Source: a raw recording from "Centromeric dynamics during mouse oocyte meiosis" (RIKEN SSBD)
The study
The project collects confocal time-lapses of mouse oocytes on SUMO, PIAS ligases, Sgo2 and PP2A at centromeres, and on centromeric cohesion in meiosis.

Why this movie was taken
It is one of several recordings of oocytes expressing mNeonGreen-PIAS(dn)-Rec8f-CENP-C, a dominant-negative PIAS tethered to kinetochores through what is, by its name, a cleavable Rec8 fragment. A companion set uses a non-cleavable fragment, Rec8f(nc), presumably for comparison. Left panel: fluorescence, maximum projection of 10 planes 2.6 µm apart; green is mNeonGreen on the fusion, magenta is H2B-mCherry (chromosomes). Right panel: transmitted light, middle plane only. Field 30 µm, 0.119 µm per pixel. 160 frames, about 5.85 min apart, from 0 to 930.9 min; the stage at the first frame is not recorded. Ten frames are missing and black. Whole-field jumps are probably the microscope re-centring. Images are smoothed, gamma 0.8, with one fixed contrast per channel, so a weak channel may show mostly background; bleaching is uncorrected. The projection hides depth. The recording was not chosen for what it shows and may be uneventful.

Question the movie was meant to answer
Where and when is the tethered fusion detectable, and how do the chromosomes behave over time in an oocyte expressing it?

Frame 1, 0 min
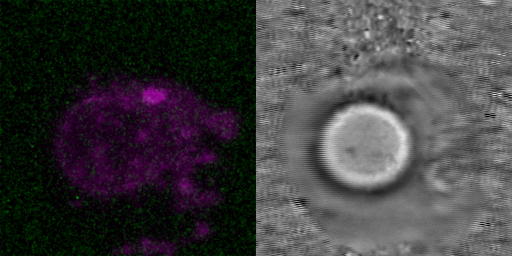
This is a fully grown mouse oocyte at the germinal vesicle (GV) stage, held in prophase I with its homologues paired as bivalents. In such oocytes Cdk1 activation dissolves the nuclear envelope, chromatin condenses, and a spindle aligns the bivalents. Separase then cleaves Rec8 cohesin along the arms, while Sgo2-PP2A protects it at centromeres so that sister chromatids stay together until meiosis II. PIAS ligases promote SUMO attachment to proteins. The fusion should bring a dominant-negative PIAS to kinetochores through CENP-C, and separase cutting the Rec8 fragment would presumably release the mNeonGreen-PIAS part at anaphase I, unless that fragment is also protected.

For now the nucleus is intact: transmitted light shows a nucleolus about 10 µm wide inside the faint outline of a GV about 24 µm across. H2B-mCherry reports decondensed chromatin wrapped around the nucleolus, with threads reaching into the nucleoplasm and one dense clump at the nucleolar edge, probably a chromocentre of clustered pericentromeric heterochromatin. This resembles the surrounded-nucleolus state, which in other work marks oocytes that are transcriptionally silent and mostly competent to mature. mNeonGreen shows no centromeric foci above noise, so the fusion may be unexpressed, too dilute or not yet concentrated at centromeres.

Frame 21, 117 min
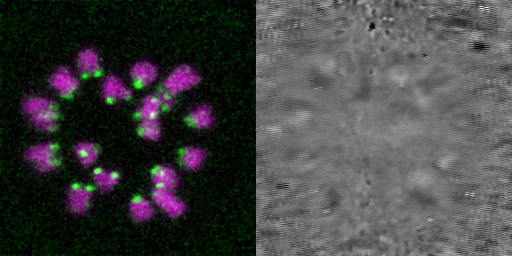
The oocyte has resumed meiosis and entered prometaphase I. The large nucleolus was still present at 23 min; by 29 min it and the clear GV interior had gone, and chromatin had contracted into a tangled cluster, so the envelope broke down at about 23-29 min. This timing suggests Cdk1 activation. The cluster then resolved into compact bivalents, which spread over about an hour into an open ring roughly 20 µm across.

mNeonGreen appears with envelope loss: faint centromeric foci at 29 min, distinct ones by 35. Envelope loss may have let the fusion in, or M-phase kinases may have strengthened CENP-C binding; condensation could also contribute. The fusion also coats chromosome arms, most strongly at about 64 min, and this arm signal roughly halves by 100-117 min while foci stay bright, so the fusion becomes more confined to centromeres. Many foci are paired, probably homologous centromeres with merged sisters.

Most foci now face the ring's interior, with arms outward. This matches the prometaphase belt described in mouse oocytes, where microtubules push arms outward around an assembling spindle, here unlabelled. Bi-orientation cannot be judged in projection. Tethered PIAS(dn) has not prevented breakdown, condensation or this arrangement.

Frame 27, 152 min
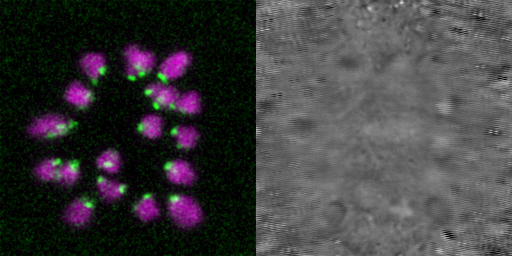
The oocyte is still in prometaphase I, roughly 110 to 135 minutes after envelope breakdown, and its bivalents are rearranging within the belt rather than congressing to a plate. The crowded bivalents on one side separate by about 141 min and spread along the ring, leaving one lying alone just inside it. Others jostle by a micrometre or two and turn their foci between frames, while the centre stays open. The ring narrows slightly and lengthens, which could mean that the unlabelled spindle is reshaping, but a tilt would look the same.

Centromeres mostly stay turned inward, and by 152 min one bivalent is drawn out with its foci at the inner tip. This suggests tugging by changeable microtubule contacts; in mouse oocytes stable end-on attachments form hours into prometaphase.

mNeonGreen persists on the centromeres without clear loss, as expected if separase is still inhibited and the Rec8 linker uncut. No homologues visibly separate.

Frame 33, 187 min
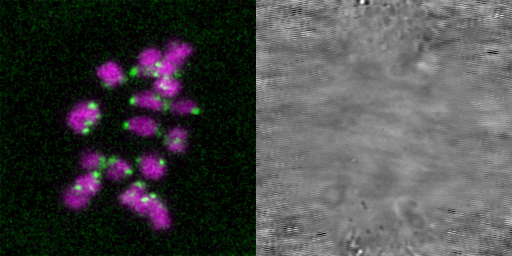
The oocyte is moving from the prometaphase belt towards biorientation, as its bivalents leave the open ring and some are stretched along a shared axis. Until about 164 min they mainly jostle and turn. The array then narrows from about 20 to 16 µm across while keeping its length near 22 µm, which suggests that a bipolar spindle is elongating across it; a tilt could contribute, since the spindle is unlabelled.

The clearest change comes at 181-187 min. Neighbouring bivalents lie parallel and drawn out, with a sharp mNeonGreen focus at one tip and, in at least two by 187 min, a fainter one at the other. Another carries its focus on the array's outer side, so centromeres no longer all face inward. Homologous kinetochores are probably being pulled towards opposite poles while arm cohesion resists. Other bivalents remain rounded or clustered, so alignment is incomplete.

The fusion remains at centromeres and no homologues clearly separate, so nothing indicates that separase has acted.

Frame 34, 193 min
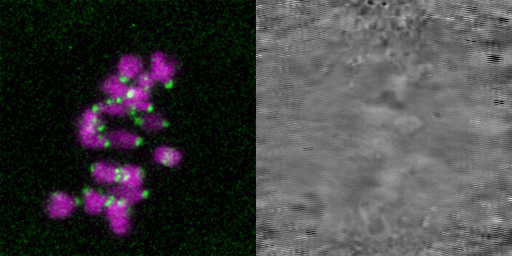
The bivalents are congressing: within one six-minute step most have gathered from the loose array into an irregular column about 8-12 µm wide and still roughly 21 µm long. More of them now lie crosswise to the column, and at least two in its middle carry an mNeonGreen focus at each tip with continuous chromatin between. This strengthens the reading of biorientation, with homologous kinetochores pulled towards opposite poles while uncut arm cohesin holds the pair together. The unlabelled spindle probably runs across the column, although its turning in the projection could exaggerate the narrowing.

Alignment is incomplete. One rounded bivalent sits outside each flank, the column is bent, and several bivalents overlap at both ends. One straggler's visible focus faces the column, so it may be moving in along neighbouring microtubules, but this frame cannot show its attachment.

The fusion stays at centromeres, so tethered PIAS(dn) has not blocked this alignment.

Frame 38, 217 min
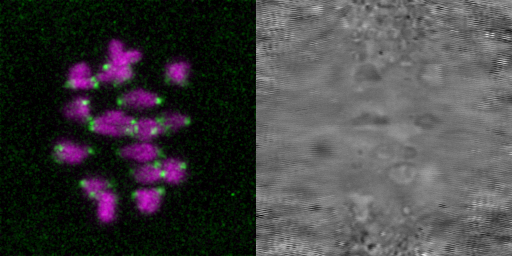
More bivalents are now bioriented, but they are not yet held at one equator. By 211 min at least four lie parallel and stretched, with mNeonGreen-marked centromeres at opposite tips about 4-5 µm apart and unbroken chromatin between. That shared direction suggests a bipolar spindle running across the array, as does the granule-poor cytoplasm in transmitted light, since spindles exclude organelles. Opposing kinetochore pull is probably stretching each pair against intact arm cohesion.

The gathering at 193 min holds until about 205 min, then partly relaxes as bivalents move back onto both flanks. The loss is modest: the array spans about 14 µm along the presumed spindle axis at 199-205 min and 16 µm at 217. By 217 min one bivalent lies alone on a flank that was empty six minutes earlier. Changeable attachments and unbalanced pulling would explain this, although turning of the spindle may add to it. Several bivalents remain rounded or clustered.

Foci persist and homologues stay joined, so nothing suggests separase activity or a PIAS(dn) block to biorientation.

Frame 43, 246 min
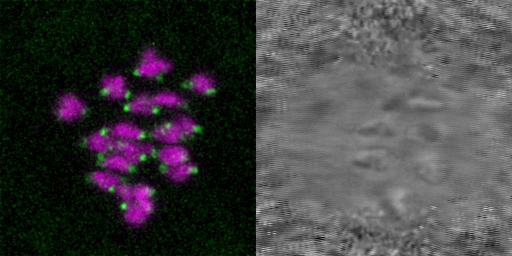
The oocyte is still in prometaphase I, 205 to 230 minutes after envelope breakdown: the spindle keeps many bivalents under bipolar tension but has not gathered them at one equator. Many inner bivalents remain drawn out along the presumed spindle axis with mNeonGreen at opposite tips, yet their midpoints are staggered and neighbours change from frame to frame.

Movements run both ways. On one flank a two-tipped bivalent appears to join its neighbours, although overlap makes its track uncertain. On the same flank, two overlapping bivalents part at 234-240 min, and by 246 min the outer one is isolated about 4 µm from its former partner, widening the array to nearly 19 µm. Its only visible focus is faint and faces inward, so it may lack balanced attachment, but a tilted bivalent would look similar. Kinetochores probably still exchange microtubules; in other studies Aurora B/C destabilises incorrect attachments at this stage.

Foci persist and no bivalent visibly splits into homologues, so there is still no sign of separase activity.

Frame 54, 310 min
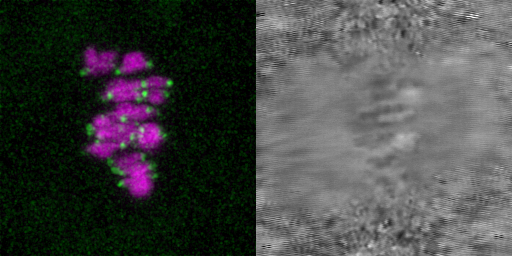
The spindle is now congressing the bivalents steadily, carrying the oocyte into late prometaphase I about 270 to 290 minutes after envelope breakdown. The array narrows along the presumed spindle axis from about 19 to 15 µm by 258 min, then more slowly to about 11 µm. Because it also shortens from 21 to 18 µm, tilt alone is a weaker explanation, and the lasting trend contrasts with the reversible gathering at 193 min.

The bivalent isolated at 246 min is no longer separate from the array, so its earlier position was temporary. Many bivalents carry mNeonGreen-marked centromeres at opposite tips. Kinetochore fibres are probably stabilising and balancing their pull, while faint streaks along this axis in transmitted light fit an unlabelled spindle.

Some bivalents still lie end to end across the column, so this is not yet a tight metaphase plate. Persistent foci and no clear homologue separation give no sign of separase activity; PIAS(dn) has not blocked congression.

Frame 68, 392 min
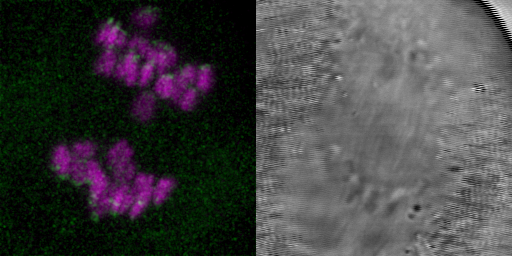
The oocyte has entered anaphase I: homologues are still together at 386 min, and by 392 min they have parted into two chromosome sets about 14 µm apart, roughly 360 to 370 minutes after envelope breakdown. Separase has presumably cut arm Rec8, ending the resistance that kept bivalents stretched. Most mNeonGreen foci lie on the poleward faces, as expected when centromeres lead. One dim chromosome mass trails each set, so segregation may be uneven.

Beforehand the array stayed ragged: one bivalent strayed poleward at 316-322 min and had rejoined by 340, and another lay off the main group at 351. The spindle's axis then turned and the cortex came into view near one pole, fitting migration towards the future polar-body site.

The foci fade gradually before anaphase, then the brightest lose about 40% of their peak between 386 and 392 min. More foci become resolvable as the homologues part, however, and the fusion signal summed over both chromosome sets hardly changes. Separate centromeres, depth and overlap could therefore explain the dimming, and oocytes carrying the non-cleavable fusion dim similarly at anaphase. Linker cleavage is possible but not shown. Tethered PIAS(dn) did not block anaphase onset.

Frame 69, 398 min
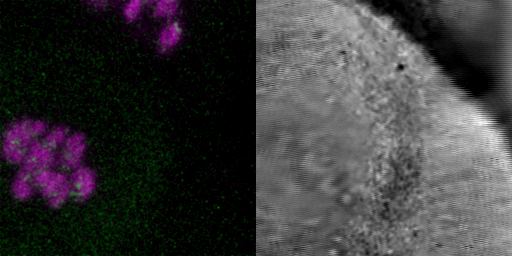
The oocyte is carrying anaphase I further: the spindle has probably elongated, pushing the two chromosome sets from about 14 µm to more than 20 µm apart, although the outer set is cut off by the field edge. Both sets shifted within the frame, so re-centring cannot explain the wider gap. No chromosome lies in the visible gap, so the dim trailing masses at 392 min were probably not lasting laggards.

The inner set has drawn from a band about 15 µm long into a cluster about 11 µm across. Poles gathering the chromosomes would do this, but a turn of the spindle could too, and would explain why mNeonGreen now lies across the set instead of on one face.

The outer set overlies the oocyte's edge in the mid-plane, as expected if it is entering a polar-body bulge, but no furrow is visible. Individual foci are fainter, but the fusion signal relative to H2B-mCherry has not fallen, so fusion remains on the retained chromosomes and nothing here separates cleavage from a change in depth.

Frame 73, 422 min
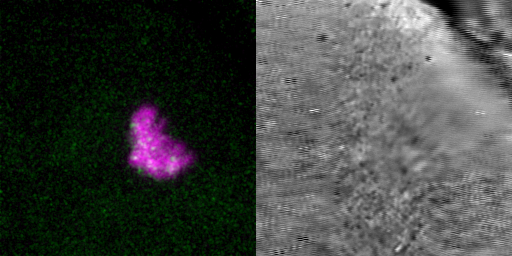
The oocyte is finishing anaphase I and appears to be expelling the outer chromosome set into the first polar body. The gap between the sets widens to nearly 30 µm by 410 min, although both are cropped. The outer set then lies well beyond the mid-plane edge of the oocyte, which by 416 min appears as a layered boundary. Cytokinesis is probable, but no furrow or sealed midbody is visible. The outer set is then out of view.

The retained chromosomes pull together into one dense mass about 8 by 9 µm, in which single chromosomes can no longer be resolved, and H2B-mCherry looks brighter. Gathering at the pole would do this, although turning may contribute. Granule-poor cytoplasm between this mass and the cortex could be the remaining spindle midzone.

Small mNeonGreen foci remain, slightly clearer by 422 min. Crowding may account for this, or uncleaved or newly made fusion at centromeres, so the 392-min dimming was not complete loss.

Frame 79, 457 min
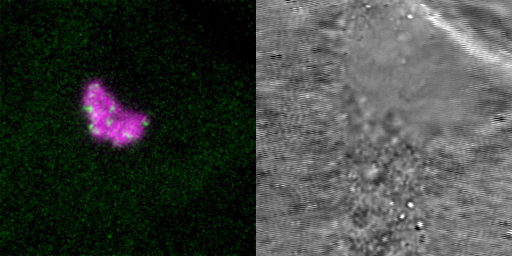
The oocyte has probably passed from telophase I into the short transition to meiosis II. The retained chromosomes stay in one compact mass and H2B-mCherry shows no decondensation, in keeping with mouse oocytes normally skipping interphase as Cdk1 activity recovers. The mass settles into a bent band about 10 µm long, its hollow side facing the cortex. It stays about 13-14 µm from the oocyte's edge, so its apparent drift is mostly that of the whole field.

mNeonGreen rises on the mass, both in foci, distinct by 451-457 min, and as a haze over the chromatin, although bleaching should dim it. Oocytes carrying the non-cleavable fusion show the same rise in compacted chromosomes, so it need not reflect separase switching off and uncut fusion reloading. Crowding of centromeres, or stronger CENP-C binding at this stage, is likelier. Foci now lie on both margins, which might mean that centromeres are reorienting; sisters cannot be resolved.

From 433 min a sharply bounded granule-free zone fills the space towards the cortex, perhaps the old midzone or a remodelling spindle that excludes organelles, though focus may have sharpened it.

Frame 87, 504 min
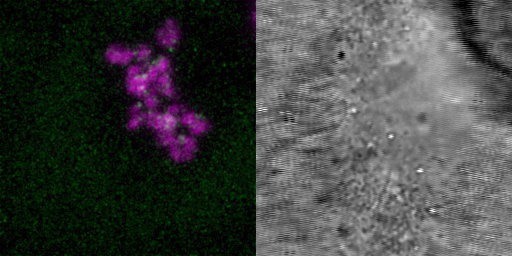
The oocyte has entered prometaphase II: the retained mass opens into separate chromosomes, presumably dyads, about 115 minutes after anaphase I onset. It stays compact until about 463 min, loosens by 474-486 min, and by 504 min is a ragged array about 17 µm long, up from 10 µm, with a few chromosomes standing clear at its ends. The chromosomes stay condensed, supporting direct passage into meiosis II. A growing spindle is probably spreading them, though turning may exaggerate the lengthening.

The array now lies roughly 4-8 µm from the cortex, down from about 13 µm, while the granule-free zone shrinks. This fits loss of the old midzone and a spindle settling near the cortex. H2B-mCherry just outside this edge at 498-504 min is probably polar-body chromosomes, supporting extrusion.

The mNeonGreen gain seen on the compact mass proves temporary: between 474 and 504 min, as the chromosomes spread, the signal on them falls by about a third, mainly through loss of the haze over the chromatin. Centromeric foci remain. They share no orientation, so biorientation is not evident, and overlap prevents judging whether sisters remain joined.

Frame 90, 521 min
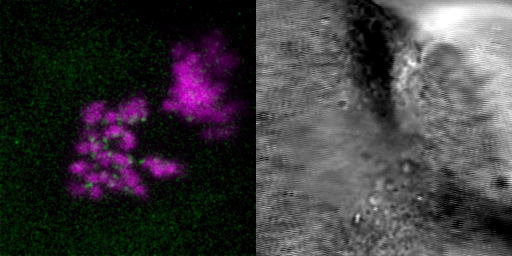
The oocyte is continuing prometaphase II, with its spindle rearranging the dyads beside a polar body that is now clearly in view. The ragged array parts into two groups about 2 µm apart at 509 min, rejoins as a hook by 515, and by 521 is a looser block about 9 by 12 µm. One chromosome projects toward the polar body, its mNeonGreen focus at the inner tip. Changeable kinetochore attachments probably drive this reshuffling, although the whole oocyte also shifts and perhaps turns.

Foci are sharper than at 504 min, so that weakening was not lasting loss. Many lie inside the block with arms outward, suggesting an early prometaphase-like arrangement without biorientation; sisters cannot be resolved.

A dark cleft separates the oocyte from a granular, rounded body overlying the second H2B-mCherry mass, strongly supporting polar-body extrusion, though the seal is not visible. That chromatin is bright but blurred, with few distinct mNeonGreen foci; it probably lies out of focus, so this does not show that its centromeres have lost the fusion.

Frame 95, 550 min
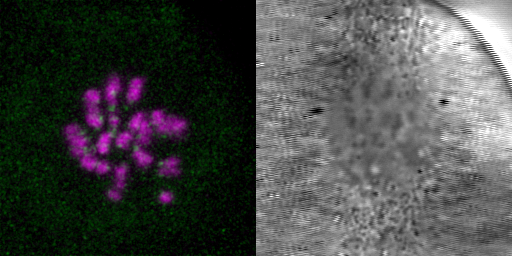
The dyads have spread into a radial array in prometaphase II, most likely around an unlabelled spindle. The block about 9 by 12 µm had opened by 539 min, and by 550 min the chromosomes occupy roughly 15 by 15 µm, many of them individually resolved. Many arms point outward like spokes, while most visible mNeonGreen foci lie toward the interior. This strengthens the belt-like reading at 521 min, with microtubules probably pushing arms outward before stable biorientation. A granule-poor zone about 11-12 µm across beneath the array fits a spindle excluding organelles.

The polar body's chromatin is faint at 539 min and then gone, as the oocyte edge in the mid-plane becomes smooth. The oocyte has therefore probably turned or changed depth, and an end-on view of the spindle could account for part of the spreading.

Small bodies stand clear at the margin, three at 544 min and one obvious at 550. They could be foreshortened dyads or separated sister chromatids, so centromeric cohesion remains unresolved. Foci persist but are weak.

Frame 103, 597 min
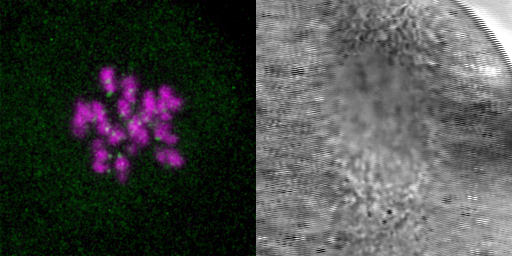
The oocyte remains in an MII-stage arrangement without a visible plate: its dyads form an even disc, then clump. By 556 min the array has tightened from about 15 to 13 µm, and it stays well spread through 580 min, with outer arms pointing outward and many mNeonGreen-marked centromeres toward the interior. A prometaphase belt would look like this, but so would a metaphase II plate seen end-on. By 591-597 min the chromosomes gather into uneven clusters separated by gaps, perhaps because attachments are still changing or the spindle is tilting.

Roughly 20 bodies can be distinguished at 556 min, near the 20 dyads expected, which argues against widespread sister separation. At least one small body stands apart repeatedly, most clearly at 568 min, and is no longer isolated at 597. At 568-591 min such a body often carries only about a fifth to a third of the average H2B-mCherry signal per dyad, so it could be a single chromatid, one of the smallest dyads, or a dyad dimmed by depth or tilt.

The granule-poor zone persists, consistent with a maintained spindle. Weak centromeric foci also persist and no anaphase II begins.

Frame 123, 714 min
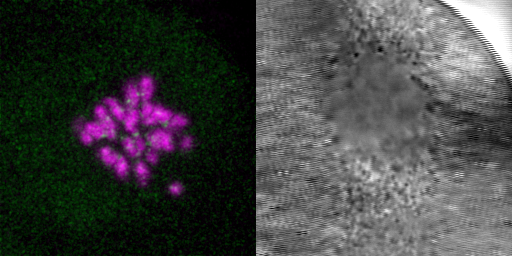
The oocyte stays in its MII-stage arrangement, with no stable plate, while the spindle fails to hold every chromosome. The main array remains about 13-14 µm across and keeps reshuffling, with gaps opening and closing.

Small bodies, roughly 1.5-2 µm across, repeatedly lie off the array. One is about 4 µm from the array at 615 min. By 638 min one lies beyond the granule-poor zone, apparently outside the spindle region. Strays appear on the side away from the cortex at 673 min, then elsewhere at 697-714 min. Their identities cannot be followed, but the clearly isolated ones mostly carry about 0.3-0.5 of the average H2B-mCherry signal per dyad, in frame after frame. Random tilt of ordinary dyads would vary more, so single chromatids or the smallest dyads are likelier, although depth could also dim them.

Loss of centromeric cohesion or unstable attachment could produce such strays. In budding yeast mitosis, SUMOylation of shugoshin stabilises sister-kinetochore biorientation (PMC8094117); whether tethered PIAS(dn) acts similarly here is a guess. Most chromosomes still look dyad-sized, arguing against wholesale sister separation. Weak mNeonGreen foci persist, mostly toward the interior, showing that some fusion remains at centromeres.

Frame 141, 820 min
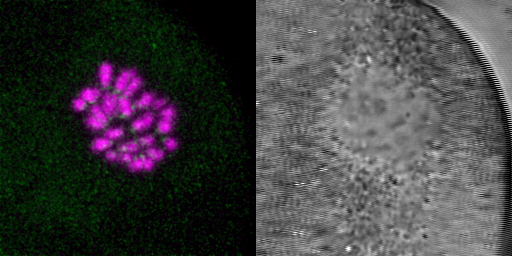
The MII spindle appears to recapture its strays, although the gathering is not yet stable. Small bodies lie off one side of the array from 738 to 773 min, up to nearly 5 µm away at 755, and two trail there at 749. At 755-761 min the array itself loosens into two groups. It then closes: by 779-785 min no body is separate, and the chromosomes form a disc about 13 µm across. One small body protrudes again at 802 min, and none is isolated at 820. Microtubules probably draw the strays back, but turning could also hide them above or below the array, and their identities are uncertain.

About 21-22 bodies at 785 min fit mostly intact dyads. Some bodies along one edge at 820 min look small, so a few single chromatids remain possible; recapture alone cannot distinguish them from tilted dyads.

The disc could be a plate seen end-on, so the absence of a side-on plate does not prove failed alignment. Weak mNeonGreen foci persist at centromeres and no anaphase II is visible, consistent with MII arrest.

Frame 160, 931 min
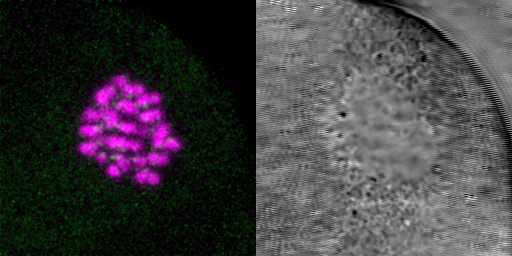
The oocyte holds its MII arrest to the end of the recording, about 540 minutes after anaphase I onset: the chromosomes stay condensed, no anaphase II occurs, and the granule-poor zone suggests that the spindle persists. The array remains 12-13 µm across, whether as an end-on plate or as incompletely aligned chromosomes.

The chromosomes still shift within it, spreading most evenly at 855 min and crowding again afterwards. By 913-931 min many elongated ones lie roughly parallel, which could reflect bipolar pulling or a tilting spindle. Strays are rarer than before 767 min. A small body bearing an mNeonGreen focus sits just off the cortical side at 913 min, and one there touches the array by 931.

About 22 bodies at 855 min, several small, slightly exceed the 20 dyads expected. A few separated sisters are possible, but overlap and tilt make the count uncertain, and wholesale cohesion loss remains unlikely. Weak centromeric foci persist, so some fusion stays tethered.

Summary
The oocyte segregates homologues in meiosis I, then keeps its chromosomes condensed for meiosis II. Its GV broke down at about 23-29 min. Bivalents formed a prometaphase belt by 117 min, with centromeres mostly facing inward. Bipolar stretching appeared at 181-187 min and was widespread by 217, with mNeonGreen-marked centromeres at opposite tips, so the unlabelled spindle was probably pulling homologues apart against arm cohesion. The gathering at 193-205 min partly relaxed, and congression then progressed at 258-310, although some bivalents later strayed. Homologues separated between 386 and 392 min, presumably after separase cut arm Rec8. The outer set moved into a probable polar body, more clearly seen at 521 min. The retained chromosomes compacted without visible decondensation and reopened into individual chromosomes, presumably dyads, by 504 min. They spread radially by 550 min and kept rearranging, with strays until 773 min. No anaphase II occurred by 931 min, consistent with MII arrest, although the array could be an end-on plate or incompletely aligned.

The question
Partly answered. Centromeric fusion is undetectable to 23 min, faint at 29, distinct by 35, and also coats arms at about an hour before concentrating at centromeres. It fades gradually through meiosis I. Foci dim at anaphase (386-392 min), but the signal summed over both sets hardly changes, and it rises temporarily while chromosomes are compact (451-474 min) before persisting weakly to 931. Two oocytes with the non-cleavable fusion show the same fading, anaphase dimming and temporary rise, so these changes are not evidence of linker cleavage. Chromosomes align imperfectly, complete anaphase I without lasting laggards in view, then enter meiosis II (504-550 min) without wholesale sister separation. The fusion therefore did not prevent maturation or anaphase I. Whether PIAS(dn) caused the unstable alignment or strays needs controls without it; sister cohesion is unresolved.

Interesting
1. Strays in meiosis II. Small bodies repeatedly left the array between 544 and 773 min, many with only about 0.2-0.5 of the average H2B-mCherry signal per dyad, and about 22 bodies were distinguishable at 855 min. Some could be single chromatids, suggesting limited loss of centromeric cohesion, or the smallest or tilted dyads. Of two companion oocytes examined, one with the same cleavable fusion formed a meiosis II array without comparable small strays, while one with the non-cleavable fusion had disordered chromosomes with several. Low to moderate confidence. Test with 3D kinetochore tracking, chromosome spreads and Rec8/Sgo2 staining, against controls without PIAS(dn).

2. Temporary mNeonGreen gain between the divisions. The signal on the retained chromosomes rose to a peak near 457-474 min despite expected bleaching and fell as they spread by 504. The same rise with the non-cleavable fusion argues against renewed loading after separase cleavage; crowding or altered CENP-C binding may explain it. The change is fairly certain, its cause is not. Test with photoconvertible fusion and quantitative 3D imaging.

3. Diffuse mNeonGreen in the cytoplasm. The diffuse signal around the chromosomes roughly doubles from 217 to 381 min, before anaphase, dips at 398, and later outlines the oocyte against the outside. It rises with the non-cleavable fusion too, so continued expression is likelier than release from centromeres, though depth or autofluorescence could contribute. Moderate confidence. Test with uninjected oocytes and immunoblots for cleavage products.

